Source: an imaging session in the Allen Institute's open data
# Two motor cortex neurons that paid best together, but fired at opposite ends of the trial

In this session two neurons in a mouse's motor cortex controlled a water spout. Either cell alone moved it slowly. Together they moved it five to six times faster, and could bring it to the mouth in under a second. Yet in 23 minutes of trial time they were clearly active together for less than two seconds.

The two cells were tied to different events. One fired as the spout arrived at the mouth, as part of a small group of neurons. The other fired as the spout was pulled away, and most strongly if the mouse had just been rewarded. They overlapped on three early trials, the fastest of the session. The mouse won eleven more with almost no overlap, and then performance collapsed, as the first cell grew quieter early in the trial and the task was made harder. The session suggests how a circuit's existing responses might limit what it can be taught.

## The circuit and the task

The upper layers of motor cortex combine sensory and thalamic input with dense local connections, and pass the result to deeper neurons that influence movement. A brain-computer interface tests how freely this circuit can be steered, by making reward depend on chosen cells. In the single-neuron version of this task, mice raise the chosen cell's activity and their success rate within tens of trials, while most neighbouring cells change little (Daie and colleagues, 2026 preprint).

Here the animal was a nine-month-old wild-type female. Twelve hand-picked cells were followed by two-photon calcium imaging, 125 micrometres deep in primary motor cortex, near the top of layer 2/3. Their cell types and the mouse's earlier training are not documented. Activity is given as the percentage rise in fluorescence above a cell's resting level, an indirect measure of firing.

Three minutes of rest were followed by 156 trials in half an hour. Each trial began with the spout withdrawing and a tone sounding. The spout then had ten seconds to travel 6 mm in about eleven steps, and a lick at the goal released water. The tongue typically first touched it at the sixth step. After a reward, the next trial waited until the controlling cells were quiet. After a miss, the spout stayed in place for about 1.3 seconds and then withdrew.

I call the two controlling neurons the approach cell and the withdrawal cell. All measurements below come from this one session.

## Joint activity was powerful and rare

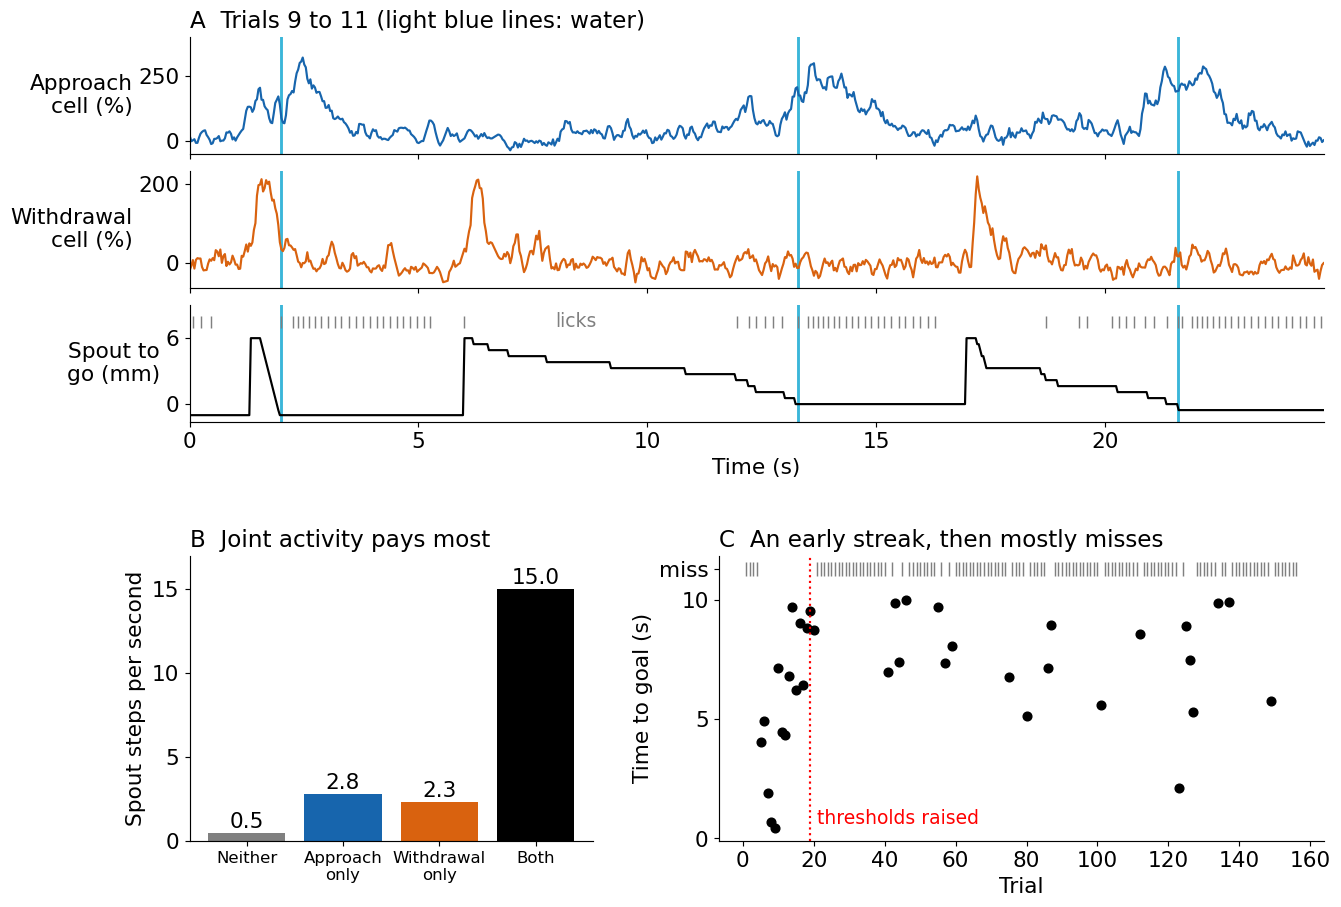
With neither cell clearly active, the spout still crept forward at 0.5 steps per second, mostly because noise in the signals flickered across their thresholds. That was enough to cover about half the distance before time ran out. The approach cell alone raised the rate to 2.8 steps per second and the withdrawal cell alone to 2.3. Both together gave about 15, three times the sum of their separate effects. This rule is inferred from how the spout moved. The rig registered the cells' activity within about 60 milliseconds, so feedback was prompt.

The pair hardly used this opportunity. During 1,383 seconds of trial time the approach cell was clearly active alone for 97 seconds, the withdrawal cell for 16, and both for 1.7. Two unrelated cells with the same activity would overlap for about 1.4 seconds. Their correlation was close to zero both at rest (−0.05) and in the task (−0.03).

Nearly all of the overlap, 92%, fell in the first second of a trial, and two thirds came in the first 20 trials, when the thresholds were lowest. It mattered when it happened. The four trials with the most overlap were the four fastest, reaching the goal in 0.4 to 2.1 seconds against a median of 7.1. The top panel shows one of them, followed by two trials in which the cells fired largely apart.

The mouse missed four trials, won sixteen in a row, and missed the next twenty. It won only 20 of the remaining 116. Overlap was not needed to win: twelve of the sixteen consecutive successes had none. Nothing suggests that the cells learned to fire together, since even against a fixed threshold their overlap did not exceed chance in any part of the session.

## The approach cell belongs to a group that wakes near the mouth

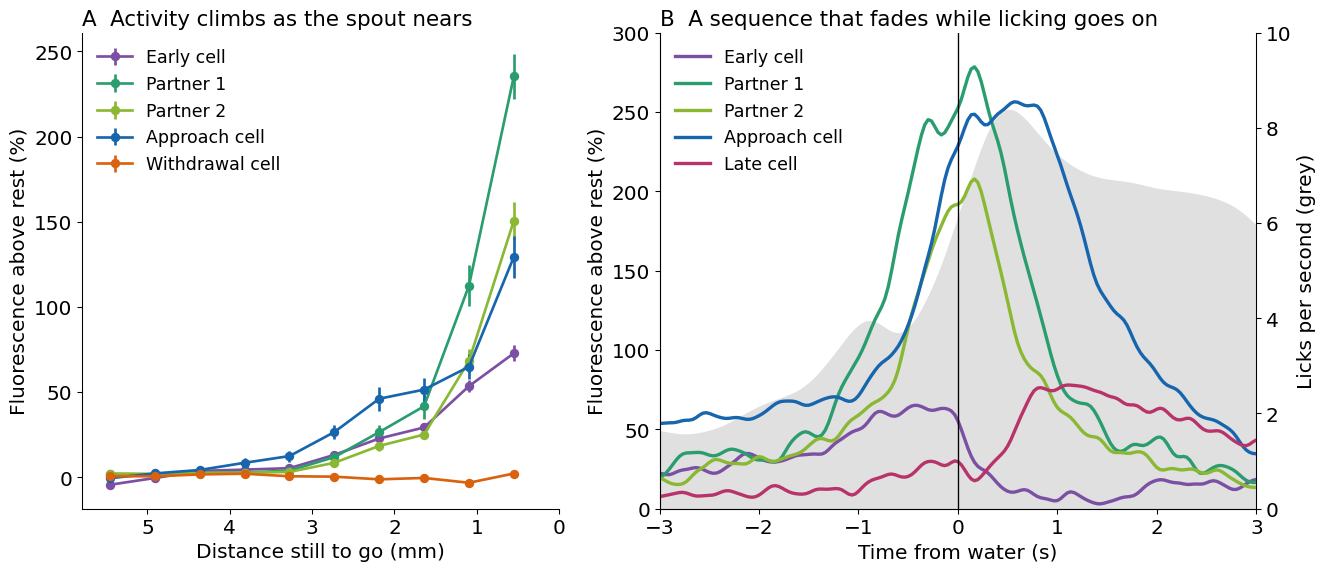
The approach cell had two partners, neither of which had any control over the spout. On average all three were nearly silent over the first half of the spout's journey and climbed steeply in the last millimetre or so. One step from the goal, the partners stood 235% and 151% above rest, and the approach cell 129%.

Before the reward, the spout's position predicted 60% and 53% of the variation in the partners' activity on held-out trials. Tongue contacts did nearly as well, at 51% and 46%, while time since the tone predicted 3% or less. The group therefore followed the spout's nearness, or something the mouse did about it, and was not counting time. Single steps had an effect. Across a ninth or tenth step, the first partner jumped by 79 percentage points within about 0.3 seconds, compared with 18 in the equal interval before. Steps far from the mouth did nothing to it.

The three acted as a group only in this situation. Their correlations were 0.62 to 0.69 across the task, but 0.08 to 0.15 at rest and equally low while the spout was far away. The approach cell never rose more than 86% during rest, yet exceeded 400% in the task. A shared input that arrives when the spout is close would explain this, although connections among cells this quiet could go unseen at rest.

The brain also shifted in depth at these moments, which can mimic activity. That is unlikely to be the main source. The approach cell's response was the same on the nine rewards with the smallest shift as on the nine with the largest (221% and 227%). The partners did respond more with large shifts (254% and 173%), but still reached 194% and 109% with small ones. Motion added almost nothing to the prediction from position and licking. Several other cells stayed flat or dimmed, which also argues against a general glow from the surrounding tissue.

## The group fires before water is secured and fades during drinking

Five cells formed a sequence around the reward. A weakly responding early cell reached half of its peak 1.7 seconds before the water. The two partners followed at 0.7 and 0.6 seconds before, and the approach cell at 0.5 seconds before. A late cell reached half of its peak 0.5 seconds after the water and stayed up for most of the drinking bout.

The approach cell was thus a late member of its own group. Its activity trailed the first partner's on 32 of 36 rewards, by about 0.4 seconds, and peaked after the water on 33. Slower calcium clearance could account for some of that lag. Either way, much of its signal was wasted: 53% of its above-threshold activity came after the spout had reached the goal, and only 32% while it could still move the spout.

Water was not needed to start the sequence. On seven trials the spout made its tenth step but time ran out. The approach cell reached 244% over the next second and a half, compared with 209% on rewarded trials, and the partners were at least as active as usual. Even the late cell began to rise. The early cell, which normally switched off as water arrived, stayed on (71% against 39%), although its small signal is the one most open to motion error.

Nor did the group simply count licks. The first partner averaged 236% in the half second before water, when the tongue touched the spout 4.7 times a second. Two to three seconds after the water, licking was faster, at 6.6 a second, and the cell had fallen to 28%.

Other work shows that neurons in the tongue and jaw region of mouse motor cortex encode where a lick is aimed (Mayrhofer and colleagues, 2019). My guess is that this group takes part in securing a nearby target with the tongue, and drops out once rhythmic drinking takes over. Touch from the approaching spout, or expectation of water, would fit too. Licks that hit nothing were not measured, so these possibilities cannot be separated.

## The withdrawal cell's burst depends on how the last trial ended

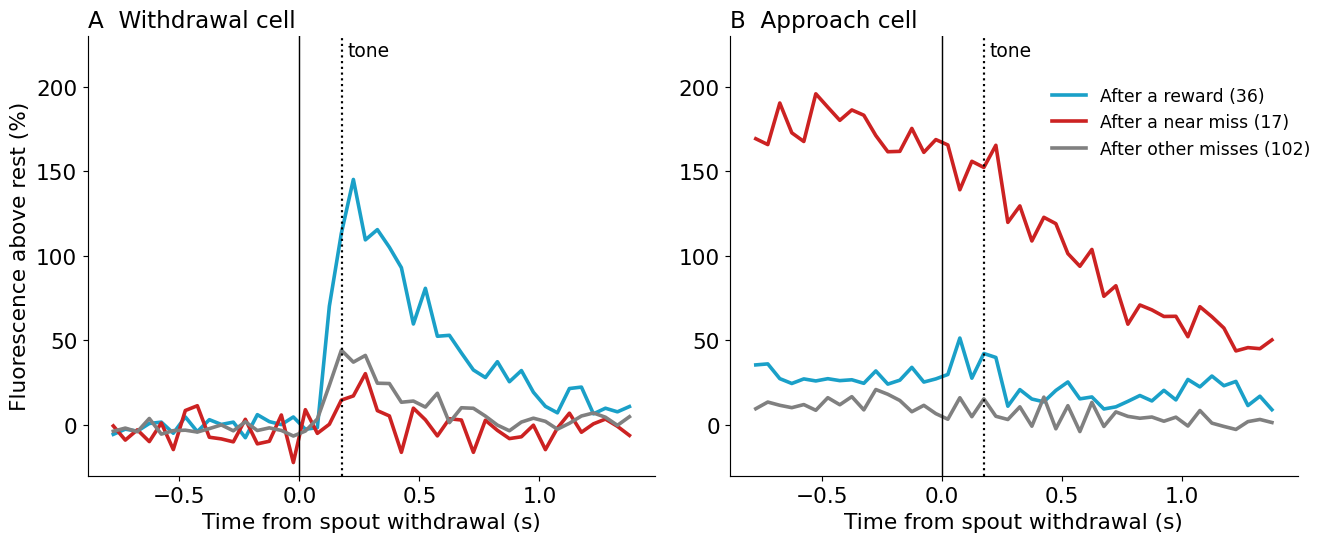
The withdrawal cell ignored the spout's approach and the water. It gave one brief burst at the start of a trial, beginning about 0.12 seconds after the spout was commanded to withdraw. The burst peaked at about 0.22 seconds and had halved by about half a second. The tone came at 0.18 seconds, when the burst was already under way. What looks like a response to the start cue is therefore more probably a response to the spout leaving, through touch, motor noise or the mouse's own reaction.

The size of the burst depended on what had just happened. It averaged 105% after the 36 rewards. After 17 near misses, in which the spout had come within about a millimetre of the goal, it averaged 13% and could not be told from zero. After the other 102 misses it averaged 30%.

The spout travelled almost as far back after a near miss as after a reward, so vibration or distance can hardly explain an eightfold difference. Nor was it just a feature of the early successes. After the winning streak had ended, the burst was still 80% after rewards and 15% after near misses. It was not a pure reward signal, however. Large bursts occasionally followed ordinary misses, including the largest of the session, and rewards differed from near misses in timing and licking as well as water.

The approach cell showed the opposite pattern at the same moment. After a near miss it still averaged 134% above rest when the burst was due. After a reward it had fallen to 23%, partly because the task waited for it to do so. So when one cell was ready, the other usually was not. On one late trial a strong burst did follow a near miss, and the spout reached the goal in 2.1 seconds, the only fast success after the ninth trial.

A plausible mechanism is that the state of reaching for the spout blocks the withdrawal response, through local inhibition or a different mouth posture, while recent drinking enhances it. The two cells could fire together, however, and the withdrawal cell did not always need the spout to move. In one 26-second wait after the fourth reward, with the spout parked and the mouse still licking, both were active together for 4.4 seconds. That is more than twice their total across all trials, and it came when it could earn nothing.

## Several responses wore down during the winning streak

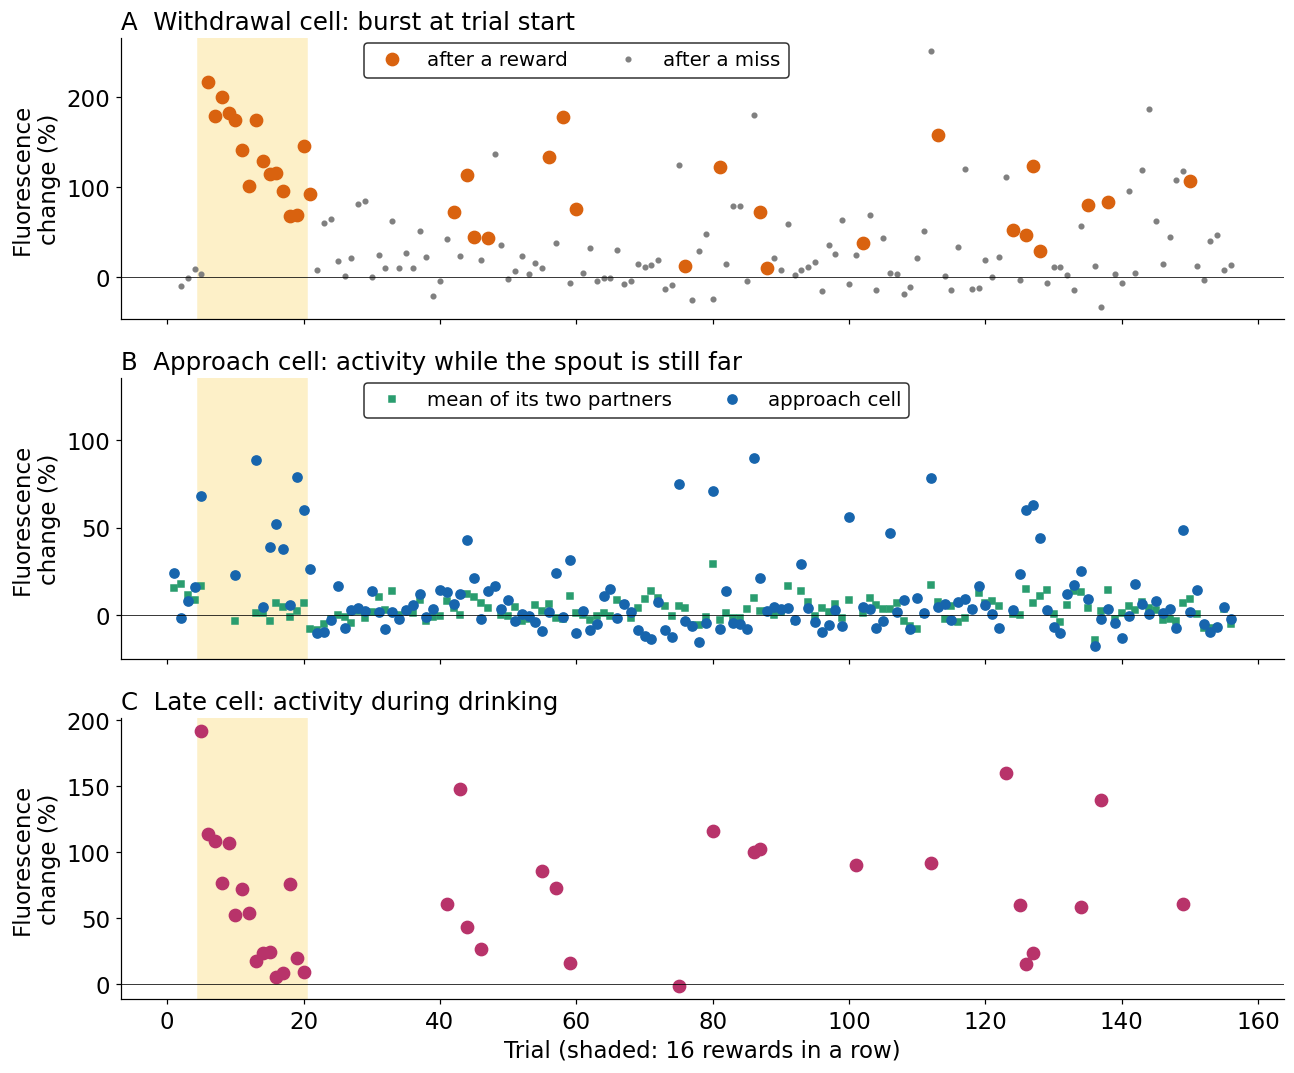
Over the sixteen consecutive rewards, which took about three minutes, the withdrawal burst halved. It fell from 194% after the first four rewards to 93% after the last four. The pause before withdrawal was shortened along the way, but burst size was unrelated to its length. The late cell faded further, from 123% to 28%, although the mouse licked at the same 7.2 times a second in both periods. The approach cell's response around the water fell from 243% to 130%.

This was not general dimming of the image. The second partner's response grew over the same rewards, from 87% to 205%. And once rewards became scarce, the approach cell recovered fully, to 255%, and the late cell partly, to 74%. The withdrawal burst did not recover.

The pattern resembles habituation to an outcome that has become routine, or the settling of arousal after the first drinks. The evidence for habituation is mixed: the first partner responded more after a long wait since the previous reward, but the late cell did not reliably do so.

The mouse also lost its head start. On trials 7 to 9 the spout made 9 to 14 steps in the first second. From trial 13 to the end of the streak it made one or two. The fading burst does not explain this by itself. On trials 6, 10 and 13 the burst was just as large as on the fast trials, yet the spout made only one to four steps in that second. The difference lay in the approach cell, which was already 101% above rest as the spout withdrew on the fast trials, against 17% on these three. A head start needed both cells.

## The approach cell could act alone, but did not keep it up

The approach cell had a second, more modest mode. On some trials it rose in the first few seconds, while the spout was still far off and its partners were silent. In the ten streak trials slow enough to show this, it averaged 46% above rest, while the partners averaged 3% and 4%. The same thing appeared on later successes, at 37% against 9% and 8%.

This is the best hint of selective control in the session. It is only a hint, since any chance rise in this cell moves the spout and so tends to end up among the successes.

During the twenty misses that followed the streak, this early activity fell to 3%. The task had also just become harder. Around trial 19 the approach cell's threshold was raised from about 47% above rest, briefly to about 90% and then to about 65%, with a smaller rise for the withdrawal cell. The mouse still won trials 19 and 20. Both the cell and the threshold probably contributed to the collapse that followed. With the spout far away, the time the cell spent above its original threshold dropped from 37% to 12%, and the new threshold cut that to 6%. Trials had already slowed to between six and ten seconds before the change. Further adjustments and a slow dimming of the cells left both thresholds near 90% by the end of the session.

The mouse had not lost interest in water. It licked on all 49 missed trials in which the spout made at least seven steps. What went missing was the early push that brought the spout near enough to wake the approach group. That push did not return in any sustained way, and the approach cell's activity in the last second before water did not grow: 129% over the first 16 rewards and 137% over the last 20.

## One cell fell quiet around rewards

Six of the twelve cells brightened around the reward: the five in the sequence and one with a broad response spanning approach and drinking. A seventh was the withdrawal cell. The other five had no consistent increase to the spout, the tone or the water. Four of them dimmed by 3 to 10% around rewards, too little to separate inhibition from motion. The fifth responded strongly to three of the first ten rewards and never did so again.

One of the dimming cells stood out. It produced 94 large calcium events, but just one fell close to a reward, where about eight would be expected by chance. It gave only one in the three minutes of the winning streak, against 29 in the four minutes of failure that followed. It did not signal failure in general, however: during the 96 later misses it gave about three events a minute, the same as at rest. It may be held down during drinking, or may follow some movement the mouse makes while waiting. It was noticed after the fact and is a single example.

## What the session suggests

In monkeys, motor cortex quickly learns interface rules that reuse its existing patterns of joint activity, and struggles with rules that need new ones (Sadtler and colleagues, 2014). This session is consistent with a two-cell version of that limit. The cells were tied to different events, the spout's arrival and its departure, and each outcome usually left at most one of them ready for the next trial. The approach response was there before the first reward and the burst was at full strength just after it, although earlier training may have shaped both. But the lesson was also hard to read. The mouse met the bonus for joint activity for less than two seconds, and about two thirds of the spout's steps came when neither cell was clearly active.

The spout was also a stimulus to the cells that moved it. Nearness recruited the approach group, which included a cell that brought the spout nearer still. A reward strengthened the next withdrawal burst too, but that alone bought little: after trial 40 the mouse won 20% of trials that followed a reward and 16% of those that followed a miss. My interpretation is that most wins began with a modest early rise in the approach cell and were finished by its response to the nearing spout. One mouse and twelve selected cells cannot show whether that early rise was learned, or whether more days of training would have brought the pair together.

